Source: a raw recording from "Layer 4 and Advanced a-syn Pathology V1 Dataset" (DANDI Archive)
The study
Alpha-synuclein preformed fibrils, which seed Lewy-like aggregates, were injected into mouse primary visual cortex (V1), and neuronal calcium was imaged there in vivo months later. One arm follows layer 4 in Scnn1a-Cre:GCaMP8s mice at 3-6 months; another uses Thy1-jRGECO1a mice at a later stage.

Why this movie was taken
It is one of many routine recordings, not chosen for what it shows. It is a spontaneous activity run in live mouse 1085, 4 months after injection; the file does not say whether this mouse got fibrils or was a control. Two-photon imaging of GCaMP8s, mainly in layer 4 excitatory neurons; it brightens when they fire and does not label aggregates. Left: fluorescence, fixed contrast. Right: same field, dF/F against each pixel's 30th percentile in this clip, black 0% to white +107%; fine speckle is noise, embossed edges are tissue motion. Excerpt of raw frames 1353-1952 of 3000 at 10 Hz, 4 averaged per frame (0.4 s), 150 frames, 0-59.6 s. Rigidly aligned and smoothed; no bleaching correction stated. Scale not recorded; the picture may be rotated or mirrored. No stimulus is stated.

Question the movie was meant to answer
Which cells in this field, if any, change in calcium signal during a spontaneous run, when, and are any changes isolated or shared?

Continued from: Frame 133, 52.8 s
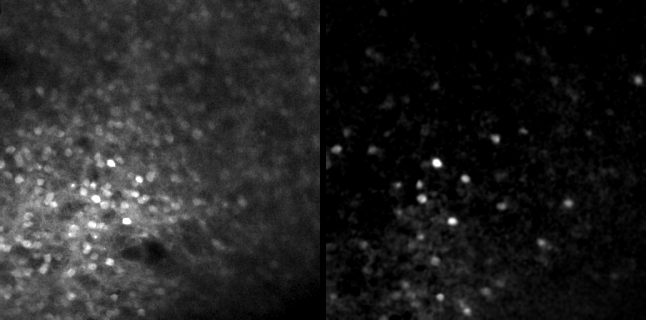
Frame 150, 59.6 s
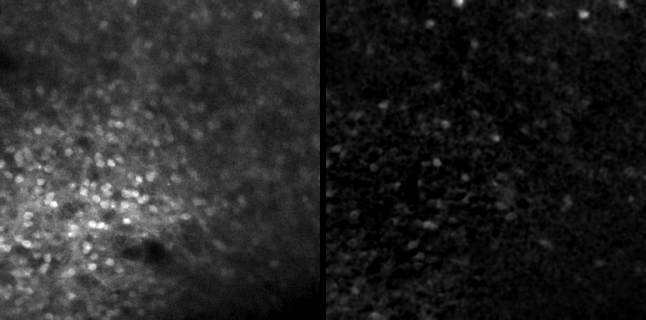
Layer 4's local bursts run down over about 7 s, interrupted by one shared rebound, and activity ends the clip in a few neurons far outside the cluster. The dominant mid-cluster neuron dims by 55.2 s, rebounds at 56.0-56.8 s and is weak by 59.6 s. The neuron above the presumed vessel falls to a low level by 55.6 s, then brightens again at 56.4 s with its mid-cluster partner, before both fade to near baseline. A neuron on the cluster's opposite side and one on its upper flank strengthen at the same time, as neuropil rises. Renewed shared input to the same set is plausible; tissue motion at 55-57 s could add to weak signals but not to such bright, cell-sized ones.

The background loss at 54.0 s leaves somata visible and cell outlines unchanged, so it could be a pause in input or a brightness change. By 59.6 s several sparse-region cells brighten, two strongly; motion could have moved the one at the field's edge into view, and it makes weak cluster signals unreliable.

Across the clip, changes are mostly isolated or shared by small, shifting groups, with no clear population-wide burst. Without the treatment being known, this cannot be tied to alpha-synuclein.

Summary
Layer 4 excitatory neurons normally combine thalamic input with excitation from one another, while inhibition keeps firing sparse. Here, with no stated stimulus, small sets of neurons took turns, and several cells fired repeatedly. Early activity was mostly isolated: an edge neuron was strongest at 0.0 s, peaked around 5.2-5.6 s and then faded. By 10.4 s four neurons were strong together, two on each side of the cluster, with several weaker cells. Local groups followed at the far edge (15.6 and 18.8-19.6 s), in a mid-cluster pair (21-26 s), at the far edge again (37-39 s) and above the presumed vessel (44-49 s). After a lull at 47.2 s a last mid-cluster group fired from 49.2 s, rebounded together at 56.4 s and ran down, leaving a few bright cells far outside the cluster at 59.6 s. Many signals outlasted GCaMP8s decay, so firing was probably repeated. Weak neuropil signal rose with some recruitment, consistent with shared synaptic input. Its abrupt field-wide drops, as at 19.6 s, came without visible focus change and may be pauses in that input, though a brightness change is not excluded.

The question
The movie answers this largely. More than a hundred candidate somata rise clearly above their surroundings at some time in the minute, but usually about 15 at once and never more than 28. Isolated changes include the edge neuron at 0.0 s and the deeper soma at 38.4 s. Shared changes involve small, selective groups, as at 8.0, 10.4, 19.6, 36.4 and 56.4 s. No population-wide burst appeared. What remains unclear is whether the diffuse signal is shared input: drops at 13.6, 19.6 and 38.8 s could still include brightness changes, and tissue motion at 42.8-44.8 and 53-57 s confounds weak signals there. Spike counts, synaptic links and any effect of alpha-synuclein cannot be judged, because treatment is unknown.

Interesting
1. The same neurons return together. The neuron above the vessel and a mid-cluster soma, well separated, fire together near 3.2, 11.2, 25.2, 51.2 and 56.4 s (correlation 0.89 after subtracting local neuropil). A different mid-cluster soma and a far-edge soma share 10.4, 15.2-15.6 and 36.4 s (0.64). Both exceed every time-shifted control within the clip. They could belong to recurring ensembles or share input. I am fairly sure of the co-firing, but the pairs were picked after the fact from few events; traces from all 3000 frames should test them.

2. Touching neurons can join with a lag and then part, as the mid-cluster pair did from 21.2 to 26.4 s. This could reflect different inputs, thresholds or inhibition. I am fairly sure of the separate timing, not the cause. Neuropil-corrected 10 Hz traces would refine the lags; holographic stimulation of single cells could test coupling.

3. Background repeatedly drops by 12-20% while somata stay bright. Most drops leave cell outlines unchanged, and in the five examined, resting somata lose proportionally less than neuropil. Other recordings in the dataset, including other mice, show similar swings. Neuropil in mouse V1 is known to be coherent over at least 200 µm (PMC5519560), so pauses in shared input, perhaps linked to arousal, are plausible. My confidence in a neural part is moderate. Record laser power, locomotion and pupil alongside a static second fluorophore.

